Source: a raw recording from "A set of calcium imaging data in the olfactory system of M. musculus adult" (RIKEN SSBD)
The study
The authors use two-photon GCaMP imaging in living mice to compare activity during nasal airflow and during odors at several dilutions, in sensory neurons, their axon terminals in olfactory bulb glomeruli, and mitral/tufted cells.

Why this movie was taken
It is one recording of many, made to follow activity within single sniff cycles. The mouse is tracheotomized, with artificial sniffing at one cycle per 0.6 s (inferred). GCaMP3 (brighter when calcium rises) is imaged in mitral/tufted cells, inferred to be dendrites in glomeruli. Odor: acetophenone 1:100 (inferred from the file label) for 12 s. Stimulus and sniff times were not recorded; onset near 55 s, hence offset near 67 s, is inferred from sampled trials of this series. Both panels show the same 429 x 24 µm strip. Top: fluorescence, lightly smoothed. Bottom: dF/F against the 48-53 s mean, 4 µm blur: black no change, red +30%, yellow +80%, white +150% or more, blue -25%, cyan -50%. There are 264 frames, 0.106 s apart, each the mean of 3 scans, from 48.0 to 75.8 s of an 81 s recording. Motion and bleaching are uncorrected; faint patches may be noise.

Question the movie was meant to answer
Does calcium in different parts of the strip change around the odor period or with the sniff cycle, and if so where, when and in which direction?

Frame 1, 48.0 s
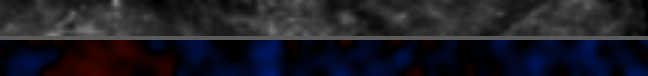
Mitral and tufted cells are the output neurons of the olfactory bulb. Each usually sends a branched apical dendrite into one glomerulus, where axons of sensory neurons sharing one odorant receptor release glutamate onto it. Depolarization and spiking let calcium into the dendrite, and GCaMP3 brightens with a short lag. Local interneurons can hold the same cells down, so an odor may excite one glomerulus and suppress its neighbour. Airflow alone can also drive some receptor neurons, probably through mechanosensitivity, giving a rhythm locked to the sniff. Acetophenone, expected near 55 s, will test how these inputs combine while artificial sniffing continues.

The cells are now in their pre-odor state. Resting fluorescence outlines a felt of fine processes with brighter, denser stretches and darker gaps, consistent with dendritic tufts in several glomeruli, although the narrow strip does not show their borders. Calcium is not uniform: one stretch roughly 80 µm long, about the width of a glomerulus, sits modestly above its own baseline mean, while much of the rest is slightly below. That stretch may hold dendrites caught at an active sniff phase, but spontaneous activity, slight tissue movement or noise could do the same. Repetition near every 0.6 s would favour the sniff.

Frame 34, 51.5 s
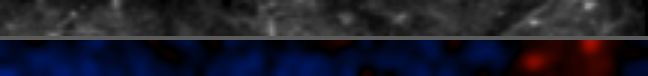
Mitral/tufted dendrites in one glomerulus-sized stretch, near the opposite end from the earlier active patch, have begun a calcium rise of their own, several seconds before the expected odor. Calcium there is slightly below baseline until 50.5 s, steps up at 50.6–50.9 s and again at 51.3–51.5 s. Two small spots about 35 µm apart reach +15–20% within a weaker rise roughly 60 µm wide. Neighbouring fibres stay in place, so calcium entry explains this better than drift. The spots are probably thick dendrites or small cell bodies. Their shared timing suggests common drive; in other work, tufts in one glomerulus are coupled by shared input, spilled glutamate and gap junctions.

Beneath the burst, a rhythm repeats about every 0.6 s along most of the strip, before any odor. Mid-strip dendrites swing by about 8–9% peak to peak, and the end holding the first patch by 5–8%, about 0.1 s earlier. The two burst steps are also one cycle apart. The period matches the artificial sniff and favours airflow-driven input, although movement in depth could add to it. The mild dips elsewhere at 51.5 s are the low phase of this cycle and need not mean inhibition.

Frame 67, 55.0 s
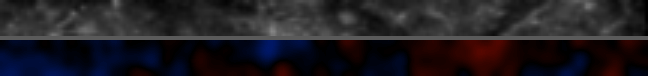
The mitral/tufted dendrites that were active at 51.5 s have returned to rest. After one last small step at 51.8–52.0 s, again one sniff period later, the stretch is back at baseline by 52.1–52.2 s. The burst therefore spans about three sniff cycles, and airflow may have timed spontaneous firing there. The final fall is fast enough to suggest that firing stopped and calcium was pumped out or buffered.

Elsewhere the 0.6 s rhythm continues without odor. The neighbouring stretch toward the middle rises to about +4–5% at 53.7, 54.3 and 54.9 s and returns to about baseline between, so what looks like a lasting rise in views one sniff apart is rhythmic. Mid-strip dendrites swing by about 8%, the opposite end by a similar amount but roughly 0.1 s earlier, and the stretch that burst by only 3–4%. These differences in size and timing fit separate glomeruli receiving airflow-driven input of different strength and latency. In other work, much of the respiration-locked drive has been attributed to mechanosensitive receptor neurons [PMC8007577]. No clear odor response has begun.

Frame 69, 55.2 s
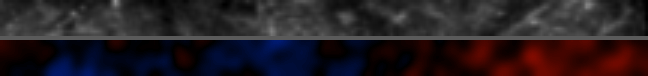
Mitral/tufted dendrites at the end of the strip that fired the 51.5 s burst are starting a new calcium rise, close to the expected arrival of acetophenone. That stretch was near baseline at 55.0–55.1 s. By 55.2 s it averages about +9%, with patches higher, over about 85 µm, and the oblique fibres there brighten without shifting. Such a fast, shared onset suggests a synchronous input, probably receptor-axon glutamate reaching many dendrites in one sniff.

The rest of the strip is following the ongoing 0.6 s rhythm. The extreme opposite end climbs from about −8% at 55.1 s to baseline, and the neighbour toward the middle turns up from zero to about +3%, while mid-strip dendrites, which peak later in the cycle, remain slightly below baseline. These small steps are what the airflow rhythm would give at this phase. The new rise therefore starts just as a sniff cycle turns upward, as expected if odor enters with the air.

One frame cannot separate odor drive from another spontaneous burst, since this stretch has already fired without odor. Growth or repetition over the next sniffs would favour odor.

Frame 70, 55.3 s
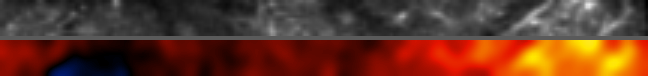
Mitral/tufted dendrites at the end of the strip that began rising at 55.2 s are now taking in calcium strongly and together. In about 0.1 s that stretch, roughly 80 µm wide, climbs from about +10% to +50–80%, and its oblique fibres brighten in place. A rise this steep probably reflects a burst of spikes driven by synchronous glutamate release, with GCaMP3 lagging slightly behind.

The neighbour toward the middle, near baseline just before, reaches roughly +25–45%. It probably belongs to another glomerulus that is driven less strongly, although some of its signal could be out-of-focus light from the stronger one.

Most remaining dendrites move from slightly below or near baseline to about +10–15%, except a small patch near the opposite end. In this one step they pass the roughly +4–5% peaks of their usual airflow rhythm, so weak, widespread odor input is likely, although a small focus shift could add to it; neither explains the much larger local rise.

The response is far stronger and broader than the 51.5 s burst, which favours acetophenone, but repetition on later sniffs is still needed.

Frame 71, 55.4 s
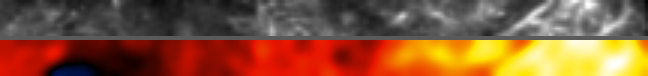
Mitral/tufted dendrites along most of the strip are now gaining calcium, in a graded pattern. The end that rose first climbs from +50–80% to roughly +90–150%, and its oblique fibres brighten in place. With no slowing yet, the burst is probably continuing, although GCaMP3's lag may prolong the rise beyond the spikes.

The neighbouring stretch reaches about +45–85%. Its strongest patches are separated from the brighter end by a weaker gap, and its own processes brighten, so most of this signal is probably its own calcium rather than out-of-focus light.

Mid-strip dendrites double or triple their small rise, to about +25–35%, without visible displacement. That favours real, weaker input over a focus shift. Their later growth could mean a longer receptor latency, or simply a weak response emerging from noise.

Dendrites near the opposite end change least, and the small below-baseline patch there shrinks, giving little support for inhibition. This breadth strengthens the case for acetophenone, but still within one sniff.

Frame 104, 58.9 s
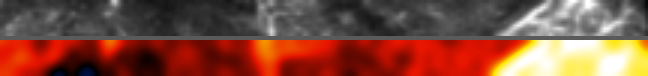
Mitral/tufted dendrites at the end that fired first now hold high calcium across about six sniff cycles, far longer than the 51.5 s burst, which strongly favours acetophenone as the drive. Most of that stretch passes +150% by 56.0 s, and its average then rises and falls with every sniff, dipping at 56.4, 57.0, 57.6, 58.2 and 58.8 s. Peaks are flattened by the display limit, so the true swing is larger than it appears. Renewed receptor input with each sniff, on top of calcium that has not had time to clear, probably sustains it.

The neighbouring glomerular stretch peaks on the first sniff, at about +73% on average, then weakens with each later one: peaks near +63, +52 and +43%, and about +36% at 59 s. Receptor adaptation or lateral inhibition could explain this. Mid-strip dendrites peak on the second and third sniffs, around 56.0–56.7 s, then also decline, swinging by about 12–18% per cycle against 8–9% before odor. The extreme opposite end cycles by about 17% and keeps peaking earlier than mid-strip. Near it, one small process builds gradually to +40–50%.

The small below-baseline patches there remain weak evidence for inhibition.

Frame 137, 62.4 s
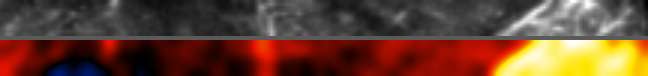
Mitral/tufted dendrites in the strongly responding stretch are still being driven on every sniff, but their calcium is slowly declining. Over six more cycles its peaks fall from about +141% to +133% and its troughs from +116% to +103%, so the +90–130% seen at 62.4 s is the low phase of a cycle rather than a new level. Peaks are still partly hidden by the display limit. Input probably continues, weakened by receptor adaptation or growing inhibition.

The weakly responding neighbour and mid-strip dendrites keep the same 0.6 s rhythm while their cycle averages ease slightly, to around +15–25%, and the small process near the opposite end falls to about +30% at its brightest. Because the decline is widespread, bleaching or slow focus drift could contribute. The extreme opposite end declines little, which argues against either as the main cause.

Near the opposite end, the two small below-baseline patches widen and merge into one about 35 µm wide, roughly 10% below baseline at its deepest. It persists across cycles, so I take it more seriously than before: interneuron-mediated suppression is possible, though drift at the strip's edge remains an alternative.

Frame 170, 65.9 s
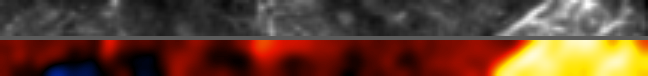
Mitral/tufted dendrites in the strongly responding stretch are still excited by each sniff about ten seconds after their response began, and the slow decline goes on. Its peaks fall from about +133% to +124% and its troughs from +103% to +90% over six cycles, at much the same rate as before, so this is a sloping, rhythmic response rather than a flat plateau. The swing now averages about 30%, larger than earlier partly because fewer peaks reach the display limit. Continued receptor volleys probably hold calcium up while adaptation or inhibition trims it; bleaching or slow focus drift could add to the slope.

The weakly driven neighbour and mid-strip dendrites cycle around averages of about +12–20%, still easing slightly. At the extreme opposite end, dendrites rise to about +27–31% and fall to +9–13% in every cycle; the drop between 63.2 and 63.5 s is one such fall and is followed by recovery to +31% at 63.75 s. This end peaks just under 0.1 s before mid-strip dendrites, which fits a shorter receptor latency.

The below-baseline patch near that end persists, reaching about −13%. Modest suppression remains possible; recovery after odor would help test it.

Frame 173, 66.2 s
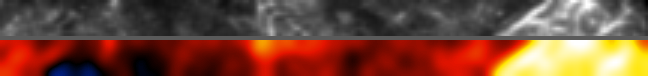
Mitral/tufted dendrites at several places along the strip gain calcium within about 0.2 s, in roughly the nineteenth sniff cycle of the odor response. The extreme opposite end rises from about +11% at 65.9 s to +26% by 66.2 s, brightening without obvious displacement. The strongly responding stretch dips to about +90% on average at 66.0 s and then regains about +115%, with patches near +150%, by 66.2 s. The weakly driven neighbour goes from about +12% to +22%, and mid-strip dendrites also rise.

This dip and rebound fits a fresh volley of receptor input in one sniff, added to sustained calcium, and it repeats what the strip has done about every 0.6 s since the odor began. The opposite end leads by a little under 0.1 s, as in earlier cycles, perhaps through shorter receptor latency. Sideways movement cannot produce it, because the rhythmic signal does not follow the edges of the fibres; a small rhythmic focus shift could still contribute. The below-baseline patch hardly changes, so the step is not uniform.

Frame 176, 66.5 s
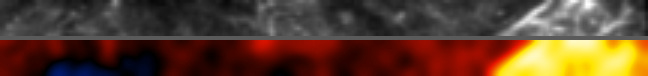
Mitral/tufted dendrites along most of the strip are now losing the calcium they gained around 66.1–66.3 s, which completes another sniff cycle. At the extreme opposite end, dendrites fall steadily from about +26% to +9% by 66.5 s. The weakly driven neighbour eases from about +24% to +16%, and the strongly responding stretch falls from about +120% to +95% on average. The rise and fall together last about 0.6 s, as in the preceding cycles. This fits a brief volley of receptor input followed by calcium removal, on top of a sustained odor response.

The below-baseline region also widens, joining its fainter neighbour to span about 70 µm. Because it widens in the falling phase, its edges probably mark dendrites whose weak sniff-driven rise has just ended; inhibition late in the sniff could add to this. The weak end's drop is fast for GCaMP3 decay, which leaves room for some movement in depth. This is not yet odor offset, because the strong response persists and its trough is close to earlier ones.

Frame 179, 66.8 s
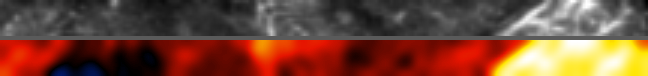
Mitral/tufted dendrites along much of the strip are gaining calcium again, about 0.6 s after the last rise, in roughly the twentieth sniff-locked cycle of the odor. Dendrites at the extreme opposite end lead, climbing from about +9% at 66.5 s to +15% at 66.6 s and +26–28% by 66.7–66.8 s. The strongly responding stretch is still at its trough, about +86%, at 66.6 s, and regains +114% by 66.8 s. The opposite end leads by a little under 0.1 s on average across the odor cycles, and by about as much over mid-strip dendrites, which carry little sustained calcium; slow decay from a high level therefore cannot be the whole reason. Receptor inputs to these glomeruli probably differ in latency.

The below-baseline region shrinks back to its main patch, so its extent varies with the sniff rather than reflecting inhibition alone. The strip cycled at this same period before odor, with the same end leading, so airflow probably sets the rhythm and acetophenone enlarges it: the strong stretch's swing has grown from about 3% to 30%. Rhythmic movement in depth could add to it, but would not be expected to grow with odor so unevenly.

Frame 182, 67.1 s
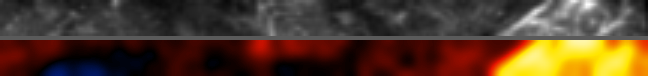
Mitral/tufted dendrites along the whole strip are losing calcium again, about 0.6 s after the previous fall, so one more sniff cycle is nearly complete. The extreme opposite end leads, dropping from about +28% at 66.8 s to +13% by 67.0 s. The strongly responding stretch holds through 66.9 s and falls clearly only at 67.0–67.1 s, matching its later rise. Such a lag is hard to get from a single uniform focus shift and favours sniff-timed input with different latencies, although slow GCaMP3 decay from a high level could also delay the fall.

The strong stretch now averages about +83% and is still falling, slightly below every earlier trough of the odor response, and its last peak, near +114%, was the lowest since odor began. Acetophenone drive may be ending, close to the inferred offset, but a deep sniff trough would look similar; a missing or weak rise near 67.4 s would favour offset. The below-baseline region widens again with the falling phase, so its edges follow the cycle while its core persists.

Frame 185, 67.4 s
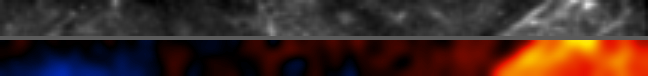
Mitral/tufted dendrites in the strongly responding stretch are losing their sustained drive: calcium falls at every step from about +80–120% to roughly +45–75%, below any earlier trough of the plateau, while the oblique fibres dim in place. The rise due near 67.3 s is missing, both here and at the extreme opposite end, which led the last two cycles. This favours acetophenone offset, near its inferred time, over a deep sniff trough. Losing nearly half the signal in 0.3 s fits calcium removal and GCaMP3 decay once receptor glutamate stops, although a pause in artificial sniffing could look similar.

The weak neighbour barely changes, near +10–15%, while the mid-strip band fades to about +5–10%. Near the opposite end, the below-baseline region spreads to about 100 µm and reaches the strip's edge, roughly 10–20% down at its core. Inhibition outlasting excitation could do this, but a slight focus shift remains possible. Recovery has not begun.

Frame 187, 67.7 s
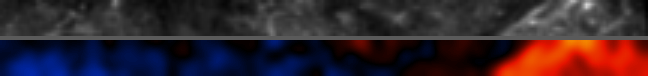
Mitral/tufted dendrites in the strongly responding stretch keep losing calcium, from about +45–75% to roughly +30–55% in 0.2 s, with no renewed rise. The fibres dim in place, which fits calcium removal and GCaMP3 decay after acetophenone input has stopped or greatly weakened.

Loss of excitation now reaches the weaker regions too. The neighbour, which had barely changed, drops from about +10–15% to near baseline or +5–10%, and most mid-strip dendrites slip slightly below baseline. Patchy below-baseline signal therefore spreads from the opposite end across about half the strip, but its core stays near −10 to −20%.

Spreading without deepening suggests that modest excitation had been hiding a shallow deficit. Lingering inhibition or loss of ongoing airflow-driven input could produce that deficit. Bleaching is too slow to cause this step but could lower the level beneath it, and a small focus shift could add to it. A rise near 67.9 s would show that sniff-driven input continues without odor.

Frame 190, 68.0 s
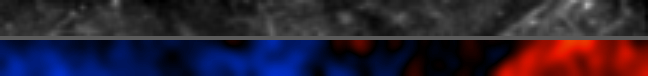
Mitral/tufted dendrites in the strongly responding stretch continue to relax after the odor: calcium eases from about +32% to +21% on average over 0.3 s. Each step is smaller than the last and roughly proportional to what remains, which fits calcium clearance and GCaMP3 decay with little new input. No rise is clear near 67.9–68.0 s along the strip, so a second sniff passes without a visible volley. The strip cycled with airflow before odor, so airflow alone would be expected to give a small rise; it may be hidden in the steep fall or be weaker than before.

Mid-strip dendrites now fall from slightly below baseline to about −10 to −20% at the lowest, as low as the older deficit at the opposite end, whose core deepens only slightly. Because the baseline includes airflow-driven calcium, dendrites that lose this input would read below it. Reduced ongoing input, perhaps from adapted receptor neurons, or inhibition outlasting excitation could therefore explain the deficit. The deepest part includes the movement-sensitive bright border, so a small focus shift remains possible. The weak neighbour hovers near baseline.

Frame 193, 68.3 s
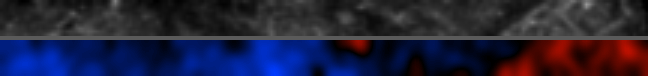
Mitral/tufted dendrites in the strongly responding stretch keep clearing calcium, from about +21% to +11% on average, with one small pocket now near baseline. Its oblique fibres dim in place, which argues against sideways movement. Since 67.1 s the fall has followed one smooth exponential with a time constant of about 0.55 s, as expected if receptor drive simply stopped and calcium and GCaMP3 relaxed together; no renewed input is needed to explain it.

The weak neighbour slips from baseline to a few percent below it. Mid-strip dendrites reach roughly −15 to −25% at their lowest, and the extreme opposite end sinks from about −10% to −15%. This low point falls where the pre-odor rhythm would put a trough, so part of the step may be the sniff cycle on top of a lower level. Reduced ongoing input or lingering inhibition could lower that level, but bleaching or a small focus shift could contribute. One small mid-strip spot stays near +15–25%, so the loss is not uniform. This interval falls before the next possible sniff rise, near 68.6 s, and cannot test for it.

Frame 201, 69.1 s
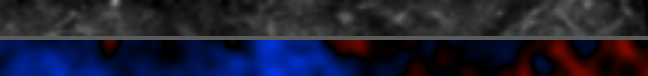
Mitral/tufted dendrites in the strongly responding stretch are close to rest. Over 0.8 s they fall only from about +11% to +4% on average, with a few pockets slightly below baseline. The remaining signal follows some oblique fibres, so calcium or residual firing may persist longer in certain dendrites.

A small sniff-timed rise now appears without odor. Mid-strip dendrites lift by about 5% at 68.6–68.7 s, the extreme opposite end moves from about −15% to −11% at 68.6 s and rises again by 69.1 s, and the weak neighbour goes from about −3% to +1% before slipping back. The timing continues the rhythm seen before and during odor, which makes airflow-driven input more likely than flicker. The swing is smaller than before odor, and the strong stretch shows at most a pause in its decay.

Mid-strip dendrites stay low, about −15 to −25% at the lowest, and the opposite end shows little net recovery. A weaker rhythm together with a lower level fits reduced airflow-driven input, perhaps because receptor neurons adapted during the odor; in other work, prolonged odor lowers peripheral input to glomeruli [PMC4585128]. Lingering inhibition or focus drift at the bright mid-strip border remains possible.

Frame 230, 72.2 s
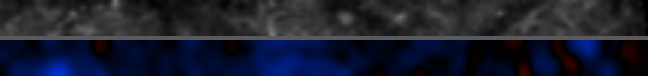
Mitral/tufted dendrites along the weakly driven half still follow the sniff without odor, on a level that is slowly recovering. Mid-strip dendrites and the extreme opposite end each swing by about 4–6%, roughly half their pre-odor size, with the opposite end again leading by about 0.1 s. Steps such as the mid-strip lift at 71.0–71.1 s, and the dips between, belong to this rhythm.

Averaged over the cycles, the opposite end climbs from about −12% to −8%, while the mid-strip level beside the bright border moves only from about −11% to −10%. Such gradual return fits ongoing airflow-driven input coming back, or inhibition that outlasted excitation and then waned. Bleaching cannot produce recovery and one-way focus drift looks unlikely, although a reversible shift could. One small patch near the opposite end remains about −15 to −20%.

The formerly strong stretch is at rest on average and shows almost no rhythm. A weak signal follows parts of an oblique fibre, while pockets beside it sit 5–10% low. Two of these lie where the 51.5 s burst was brightest, and that burst raised their baseline, so they need not mean inhibition; slight movement could add to the pattern. The small raised mid-strip spot also fades.

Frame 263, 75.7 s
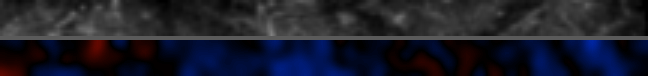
Mitral/tufted dendrites along the strip are now mostly back near pre-odor calcium, with no new burst in the eight or so seconds since acetophenone drive ended. The sniff rhythm persists in the weakly driven half: the extreme opposite end rises to about baseline at 73.4, 74.0, 75.1 and 75.7 s and falls 4–9% below it between, while mid-strip dendrites follow about 0.1 s later. Mid-strip dendrites are nearest baseline at 73.4 s because that is a sniff peak, so the low values around it are troughs rather than a failed recovery.

Beneath the rhythm, recovery continues slowly. Over this interval the opposite end's cycle average goes from about −8% to −3%, and its swing grows to about 7%, close to its pre-odor size. Mid-strip dendrites beside the bright border lag, near −8% and with half their former swing. Level and rhythm returning together favours restored airflow-driven input, although lasting inhibition or a focus change could hold mid-strip low.

The formerly strong stretch loses its last thin raised band along an oblique fibre by 75.7 s. Pockets beside it stay about 7–8% low in fixed places, partly because the 51.5 s burst raised their baseline. The weak neighbour's rise at 74.0–74.5 s is little more than flicker.

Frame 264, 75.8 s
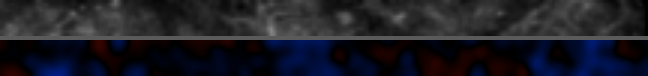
Mitral/tufted dendrites show no new burst in this last 0.1 s; they stay near pre-odor calcium, and the small changes fit one more step of the sniff cycle. The patch near the opposite end that had reached about +20% fades while mid-strip dendrites rise by about 3–4% toward baseline. That is the order seen throughout: the opposite end peaks first and mid-strip follows about 0.1 s later. Noise or slight movement could still account for individual spots.

The core beside the bright mid-strip border stays about 10–15% low, as do pockets in the formerly strong stretch. Reduced ongoing input, lingering inhibition or a focus shift could explain the first; a baseline raised by the early burst explains part of the second.

Overall, one glomerulus-sized stretch was strongly excited, probably by acetophenone, and its neighbour responded more weakly and declined over the sniffs. A 0.6 s rhythm ran through the recording: small before odor, much larger in the strong stretch during it, and weaker but still present in the other half afterward. The post-odor deficit was deepest where the pre-odor rhythm was largest, which favours lost airflow-driven input; suppression by interneurons remains unproven.

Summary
Receptor axons excite mitral/tufted dendrites within glomeruli while local interneurons can restrain them; GCaMP3 reports the resulting calcium with some lag. Before odor, most of the strip already rose and fell every 0.6 s, the artificial sniff period, by about 3–9%, and one end stretch fired a brief burst over three cycles (50.6–52.1 s). From 55.2 s that stretch, about glomerulus-sized, gained calcium within 0.2–0.3 s, passed +90% by 55.4 s and +150% in most of its area by 56.0 s. Its level then sloped down, averaging about +107% over the last cycles, with swings of about 30% on every sniff. Acetophenone probably drove it. The neighbouring stretch peaked near +73% on the first sniff, halved within about 2 s and then eased to about +18%; mid-strip dendrites peaked on the second and third sniffs. After about twenty odor cycles calcium cleared from 67.0 s with a time constant near 0.55 s. Mid-strip and opposite-end dendrites dipped below baseline, kept a weaker rhythm, and recovered partly by 75.8 s.

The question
Yes, to both parts. Around the odor, the end stretch rises strongly (55.2–55.5 s) and falls from 67.0 to 68.3 s; its neighbour, mid-strip and the extreme opposite end rise less. Calcium also follows a 0.60 s cycle before, during and after odor. Mid-strip swings are about 8–9% before odor, 11–18% during it and 3–6% after. The strong stretch goes from 3–4% to about 30% and then to 1–2%, close to noise. The opposite end peaks about 0.1 s before mid-strip in all three periods. Decreases appear as a small patch near the opposite end during odor and across the opposite half afterward. Three other recordings of this odor and field show the same rhythm, lead, patch and deficit. Sniff times were not recorded, so locking is inferred from the period. The rhythm does not follow fibre edges, which excludes sideways movement; movement in depth remains possible, and inhibition is unproven.

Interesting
1. Odor enlarged the sniff-locked swing unevenly: roughly eightfold or more in the strong stretch, about 1.3- to twofold mid-strip. Acetophenone probably adds receptor input on top of airflow-driven input in the same cycles. Confidence in the change is high, in the cause moderate. Recorded sniff times and a calcium-insensitive reference fluorophore would exclude movement in depth.

2. The extreme opposite end led mid-strip by about 0.1 s with and without odor, and in the other three recordings. This is hard to attribute to slow decay from high calcium. Different receptor latencies to airflow are likely; confidence is moderate. Imaging receptor terminals in the same glomeruli would test it.

3. The post-odor deficit was deepest where the pre-odor rhythm was largest, and both the deficit and the weakened rhythm began to recover within 8 s. Loss of airflow-driven input, perhaps by receptor adaptation, explains both; prolonged odor reduces peripheral input in other work [PMC4585128]. Lingering inhibition could look similar. Confidence is moderate. Blocking local GABA receptors while imaging terminals and dendrites together would separate these.

